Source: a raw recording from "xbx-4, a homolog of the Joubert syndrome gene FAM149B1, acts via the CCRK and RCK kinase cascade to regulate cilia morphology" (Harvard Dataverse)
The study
The authors study XBX-4, the worm homolog of the Joubert syndrome protein FAM149B1, in sensory cilia of live C. elegans, comparing wild type with dyf-18 mutants (DYF-18 is the worm CCRK kinase). GFP-tagged XBX-4 was filmed in AWA, amphid and phasmid cilia.

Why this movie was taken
It is one of many recordings collected for kymographs and particle velocity measurements. All were deposited, including those filed as not moving or discarded; which group this one belongs to is not stated. It shows a live wild-type head, imaged at the cilia of the AWA olfactory neuron. Grey is XBX-4::GFP (488 nm), expressed from a gpa-4-derived AWA promoter (promoter and tag order inferred from the file name). Dendrites and tissue autofluorescence may also appear. Single plane, full field, 512 x 512 px, 0.133 µm per pixel; 492 frames, 0.301 s apart, 0 to 147.7 s. No stimulus is recorded; age, immobilisation and orientation are unknown. Light smoothing, fixed contrast with gamma 0.55 (bright spots may clip), no bleach correction. The stack was probably motion-aligned, so shifting black edges and whole-image jumps or rotations can be artefacts.

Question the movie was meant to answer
How is XBX-4::GFP distributed in wild-type AWA cilia, and does any of the signal change position over time or not?

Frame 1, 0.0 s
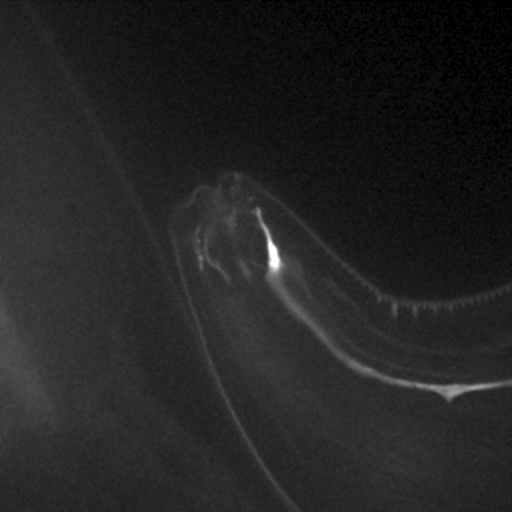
The AWA olfactory neuron sends a dendrite to the nose, where it ends in a sensory cilium. From other work, AWA has a highly branched cilium whose distal ends lie within glial processes, and it carries odorant receptors such as ODR-10, which detects diacetyl (PMC11593760). A cilium makes no protein of its own, so its contents enter through a gated base, and intraflagellar transport (IFT) motors carry many of them along microtubules; in AWA, IFT has been seen in the main stalk and very rarely in the thin branches (PMC11593760). In C. elegans the CCRK kinase DYF-18 acts upstream of DYF-5 to shape the AWA cilium, and XBX-4 regulates DYF-18 in several sensory neurons (PMC9391949). The recording tests whether XBX-4 travels along the cilium, exchanges locally or stays put.

At the start, XBX-4::GFP is strongly concentrated at the dendrite's end, in a wide zone about 4–5 µm long that is probably the ciliary base and proximal cilium; without a base marker, the boundary is uncertain. From there XBX-4 continues into a thinner process toward the nose tip. The dendrite carries a dimmer, continuous signal with a small triangular swelling, suggesting a diffuse or transiting pool, perhaps raised by transgene expression. Clipping could hide structure within the bright zone, and fine branches may lie outside this plane. The faint beaded lines across the nose could be the other AWA's cilium or autofluorescence. One frame cannot show transport.

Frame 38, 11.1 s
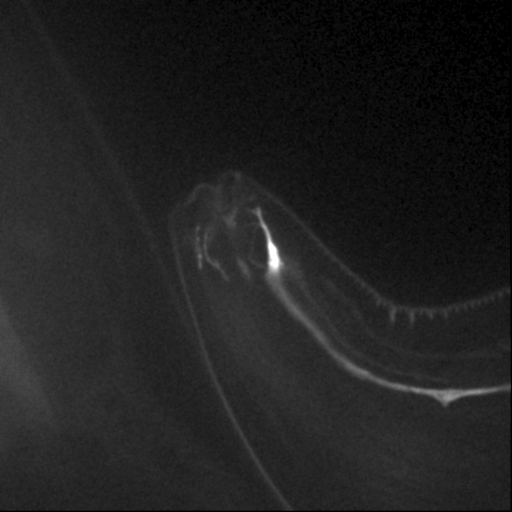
AWA's XBX-4 pool holds a steady pattern over these 11 s. The protein stays concentrated at the presumed ciliary base and proximal cilium, and the thinner process toward the nose tip keeps its length and shape. Followed frame by frame, no packet advances or returns along the process. This argues against bulk redistribution and against bright IFT trains: at the roughly 0.5–1 µm/s typical of IFT in other C. elegans cilia, a train about 10% brighter than the process would probably have stood out. Fainter trains could still pass, and any movement inside the clipped base is hidden.

What moves is the animal. The dendrite's triangular swelling shifts a little under 1 µm relative to the cilium, but the neighbouring ridged cuticle shifts by a similar amount in much the same direction. A slight, gradual head bend or slide, seen relative to an aligned nose, probably carries the dendrite along. The swelling keeps its form, so it looks more like a stable varicosity than the travelling cargo a transiting pool might suggest.

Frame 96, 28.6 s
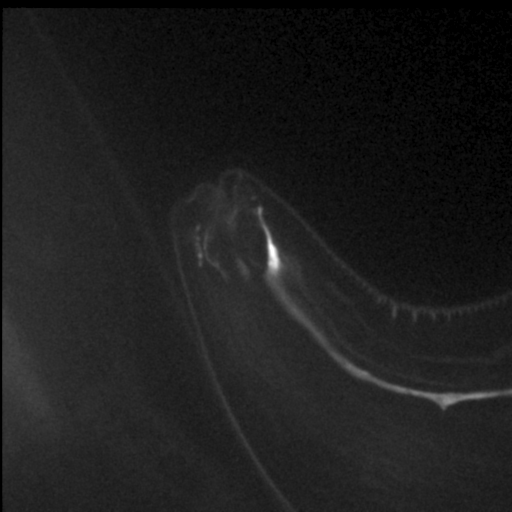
AWA keeps its XBX-4 in the same compartments, but all of them dim, and the process toward the nose tip dims most. Between about 26.5 and 29 s the process loses roughly a third of its signal, while the base zone falls by about a tenth, although clipping hides some of its loss. Export from the base would brighten the process, so this is not export. Bleaching is steady, as surrounding tissue dims by about a quarter over the first 28 s, and cannot produce such a fast step. The hook at the process end vanishes and the faint spot just beyond it sharpens over the same seconds, as the view of the lips changes. The best explanation is that the nose shifts through focus and the process partly leaves the plane; the spot is then a branch or neighbouring structure crossing it, not arriving cargo.

The dendritic swelling keeps its shape and moves about 0.5 µm. The posterior dendrite and cuticle swing away from the inside of the bend by a similar amount, while the cuticle nearer the head mostly slides about 0.3 µm posteriorly. The head bend is probably loosening slightly. Before the focal shift, no packet is seen moving along the process.

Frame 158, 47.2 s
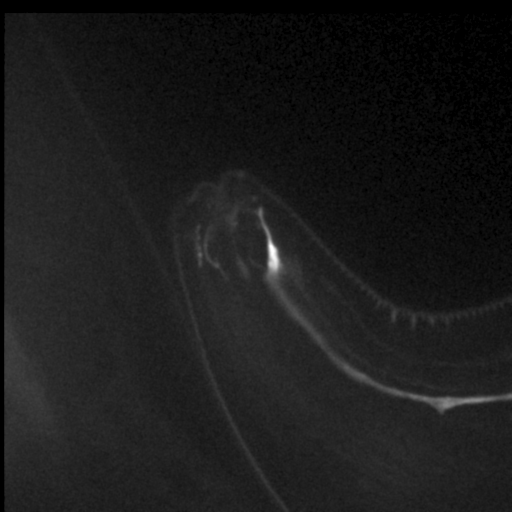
AWA still holds XBX-4 in a stable arrangement at the cilium. The presumed ciliary base and proximal cilium stay richest with little further loss, and the thinner process, which dims a little more until about 31 s, regains some signal by 36 s and ends at the same place beside the nose tip. The dendrite changes more: between about 33 and 36 s its middle stretch loses roughly a third of its signal, while the base, the swelling behind it and the nearby tissue hardly change. No neighbouring stretch gains what is lost, so the dendrite probably slips out of focus there rather than emptying.

The faint spot just beyond the process end has stayed put for about 19 s, which favours a fixed branch or neighbouring structure over an arriving packet. The beaded line across the nose is also stationary, so its beads are not behaving like transported cargo. XBX-4-bearing branches and autofluorescent tissue cannot be separated in the fine curved structures near the cilium.

Relative to the nose, the dendritic swelling and ridged cuticle both shift about 0.5–0.7 µm in a similar direction, again consistent with slight head movement seen in a nose-aligned frame. The swelling keeps its form and its place along the dendrite. Persistence of the pools does not exclude rapid molecular exchange or faint IFT trains.

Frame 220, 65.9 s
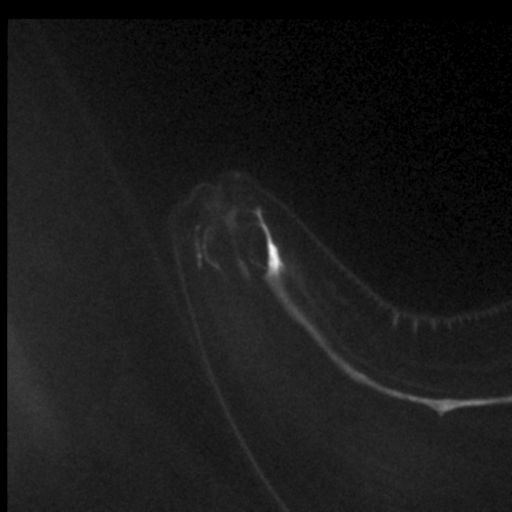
AWA keeps XBX-4 concentrated at the presumed ciliary base and proximal cilium, with a weaker supply along the process and dendrite. The process reaches almost the same point beside the nose tip, and nothing here shows net export or a travelling packet. The hooked or forked process end reappears within about 3 s near 51 s, just as the faint spot beyond it fades and the process and base brighten slightly together. A similar hook was visible at about 13–22 s, so this is not new growth. A small side projection at the base also becomes easier to see. These linked changes fit a small shift in focus that exposes a different part of a branched cilium. The side projection may be a short branch from the membrane around the ciliary base; wild-type AWA neurons carry up to four of these (PMC11593760).

The ridged cuticle shifts about 0.6 µm toward the dendrite relative to the nose, but the dendritic swelling moves only about 0.2–0.3 µm and keeps its shape. This unequal movement fits slight tissue bending or tilt. A stable pool could still hide rapid exchange or faint IFT trains.

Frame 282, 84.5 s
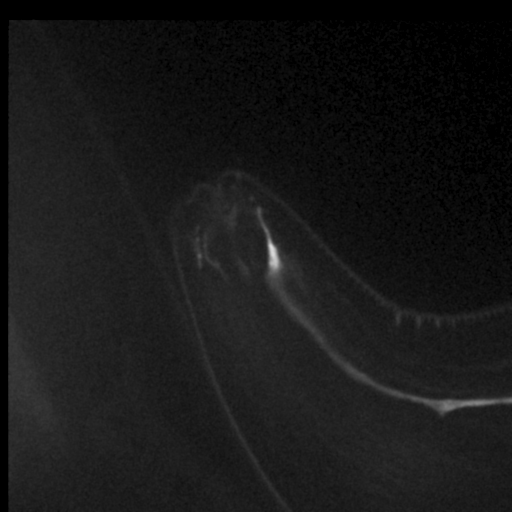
AWA still shows no net movement of XBX-4 out of the presumed ciliary base and proximal cilium, although the signal drops in two steps. At about 72 s the base zone, process and dendrite all dim by roughly 15–20% within a second, the dendrite by as much as the rest, while the surrounding tissue does not change. From about 79 s the base and process dim again, the process to about 60% of its level before the first step, and at 84.5 s they are just beginning to recover. Bleaching cannot act this abruptly or reverse, and no compartment gains what another loses, so the neuron has moved partly out of focus.

The process ends at essentially the same point, but its hooked or forked end now looks single. From about 78 s a faint spot is again visible just beyond it, and the fine curve beside the base fades. The spot's return, with no packet seen travelling to it, supports the earlier idea of a fixed branch or neighbouring structure re-entering the plane as the nose shifts.

Relative to the nose, the ridged cuticle slides about 0.5 µm posteriorly, while the dendritic swelling moves only about 0.2 µm and keeps its form, consistent with slight bending or tilt. Faint IFT trains and rapid exchange remain unresolved.

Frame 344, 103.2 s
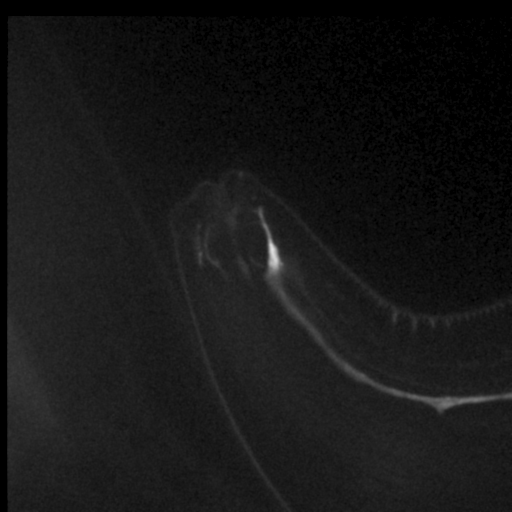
AWA's XBX-4 signal comes back: from 84.5 to about 90 s the base zone brightens by roughly 15% and the process by more than a third, then both decline slowly. The two rise together and the surrounding tissue does not brighten, so the process is not filling at the base's expense. The recovery shows that the preceding dip was largely focal and that little XBX-4 was lost. The presumed ciliary base and proximal cilium remain richest, and the process ends at the same point beside the nose tip.

The hook at the process end returns at about 88 s, fades near 101 s and is faint at the end. The base's small side projection and the fine curve beside it are easier to see again, while the spot beyond the process end fades and the lips and beaded line blur. This partly restores the view near 66 s. Such reversals favour the nose shifting back and forth through focus over growth or cargo delivery.

Relative to the nose, the ridged cuticle moves back anteriorly by about 0.5 µm, and the dendritic swelling follows by roughly 0.3 µm without changing shape, so the live head is probably flexing slightly. No packet is seen moving along the process once it is back in focus; rapid exchange and faint IFT trains remain unresolved.

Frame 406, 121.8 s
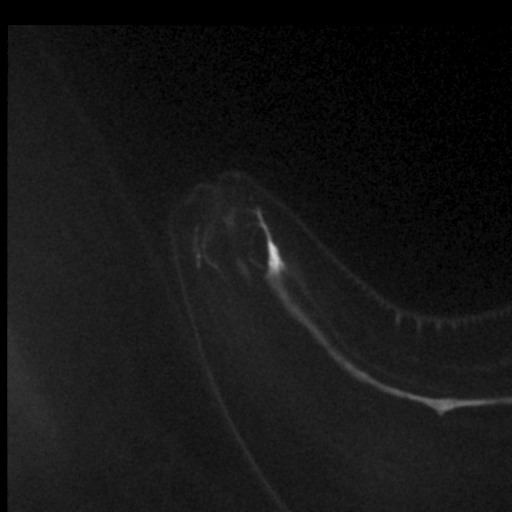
AWA holds XBX-4 where it was: the presumed ciliary base and proximal cilium remain brightest and do not clearly dim further, the process stops at nearly the same point beside the nose tip, and no packet is seen advancing or returning. The process looks slightly fainter and its end softer, but the lips blur too, and the side projection and curved line beside the base become clearer. The nose tilting through focus explains this better than loss or branch growth.

The head bend seems to tighten slightly until about 109 s, then relax more visibly. Relative to the nose, the posterior dendrite and cuticle swing away by up to about 1 µm, and the ridges slide about 0.5 µm posteriorly. Weak body-wall muscle activity or passive drift could cause this. The dendritic swelling moves only about 0.2 µm and keeps its shape, again fitting a fixed varicosity. A stable pool still cannot exclude rapid exchange or small IFT trains.

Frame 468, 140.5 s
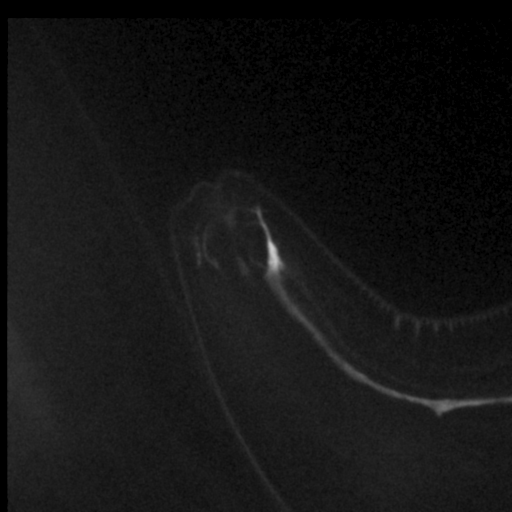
AWA still maintains the same XBX-4 distribution: the presumed ciliary base and proximal cilium stay richest, with only a slow dimming that matches the surrounding tissue, while the process and dendrite gain nothing. The process reaches the same point beside the nose tip. Followed frame by frame, no packet moves steadily along it in either direction. Over 140 s, then, the main pools persist without net relocation, although rapid turnover within them or faint IFT trains could still be hidden.

The short hook at the process end and a fine filament leaving the process below it are about as clear now as at 121.8 s, after weakening in between without changing place. They behave like fixed AWA branches that drift in and out of the plane rather than new growth. The lip outlines sharpen, while the base's side projection and nearby curve remain visible. Earlier, lip and base details tended to alternate, so a single rocking tilt is too simple; the nose probably twists or shifts too.

Relative to the nose, the ridged cuticle moves about 0.5 µm, mainly toward the dendrite. The varicosity moves about 0.3 µm in a similar direction without changing shape, consistent with slight head flexing.

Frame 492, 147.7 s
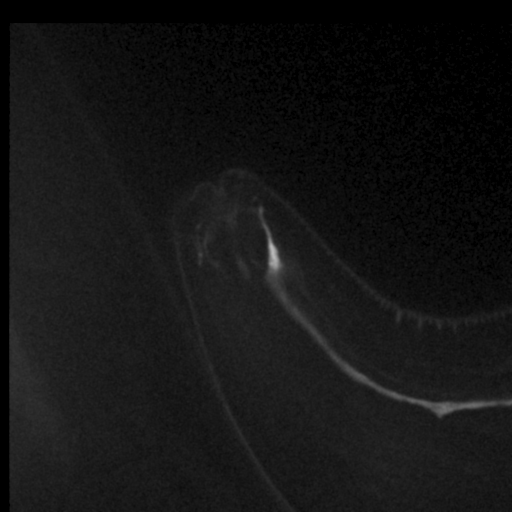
AWA ends the recording with XBX-4 where it began: richest at the presumed ciliary base and proximal cilium, weaker in the thin process and dendrite. From about 142.5 s the cilium dims again, the process by roughly a third and the base zone by about a fifth, while the dendrite and surrounding tissue hardly change. The process loses proportionally more than the base, which is the opposite of export, and bleaching would have dimmed everything. The cilium has most likely slipped partly out of focus.

The hook at the process end weakens and its tip looks blunter, while the faint spot just beyond it becomes clearer. No packet is seen travelling there, and nearby curved nose structures fade too, again favouring fixed branches or neighbouring tissue passing through the plane. The ridged cuticle nearest the head shifts about 0.5 µm away from the dendrite and about 0.4 µm posteriorly, while the varicosity barely moves, as expected from slight head flexing.

The movie thus supports a stable XBX-4 distribution over about 148 s, with steady bleaching and brief focal losses. Followed at the full frame rate, the process shows no consistent directed movement. Trains fainter than about a tenth of the process signal, or running out of this plane, could have been missed, and local exchange needs photobleaching recovery.

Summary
AWA detects odorants through a branched cilium at the end of its dendrite. Ciliary proteins are made in the cell body, so XBX-4 must enter through the base; in worm cilia, including the AWA stalk, IFT moves particles along microtubules (PMC11593760). Here, XBX-4::GFP was richest from 0 s in a 4–5 µm zone, probably the ciliary base and proximal cilium, and weaker in the thin process toward the nose and in the dendrite. This arrangement lasted to 147.7 s. Steady bleaching took more than half of the tissue signal. On top of it came abrupt losses in the cilium at about 27–29, 72, 79–86 and after 142 s, in which the process dimmed as much as the base or more; the 79–86 s dip largely reversed by 90 s. These fit focal shifts, not export. A hook and a fine filament on the process came and went in fixed places as the nose shifted. The posterior cuticle and dendrite swung outward by about 2 µm in the first 66 s, back by about 0.8 µm between 85 and 109 s, then out again, probably because the head flexed and turned slightly.

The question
XBX-4::GFP is concentrated at the presumed ciliary base and proximal cilium, continues into the thin process, and fills the dendrite more weakly, with no net relocation. Followed frame by frame, the roughly 4 µm process shows no consistent directed movement. A train about 10% brighter than the process and moving at 0.5–1.2 µm/s would probably have been noticed between the focal shifts; fainter or out-of-plane trains would not. The changes in position that I saw fit head movement, and the appearing and fading spots fit focal change. This does not mean that XBX-4 is never transported: in a recording from another wild-type AWA, signal moves repeatedly from the base toward the tip at roughly 0.4–1 µm/s, and similar outward tracks appear in a dyf-18 mutant. Why they are missing here is unknown; the plane, an inactive cilium or a large static pool could each explain it. Early clipping may hide movement in the base, and without a base marker the compartment boundary is inferred.

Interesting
1. XBX-4 falls by more than half within about 1 µm at both edges of the base zone, yet the process stays about twice as bright as the adjoining dendrite although it is thinner. This could mean retention on the ciliary side of the gate, though focus affects both. Moderate confidence in the pattern, low in the cause. A transition-zone marker, a soluble volume marker and photobleaching of the base would separate these.

2. The dendrite keeps a triangular varicosity about 30 µm behind the base, with its shape unchanged throughout. It is also present in a second recording of what appears to be the same head. It could be an attachment point, a short branch or an organelle-filled swelling. Confident that it persists, unsure what it is. Membrane, mitochondrial and glial markers in several animals would show whether it recurs and what it contains.

3. A hook at the process end, a fine filament below it and a side projection at the base are probably XBX-4-bearing branches. That second recording, in a slightly different plane, shows a longer branch crossing the nose from the process end, loops beside the process and several short projections at the base. Moderate confidence. The beaded line across the nose keeps its bead spacing and could be the other AWA's cilium or autofluorescence. Z-stacks with an AWA membrane marker, beside non-transgenic worms, would identify both.

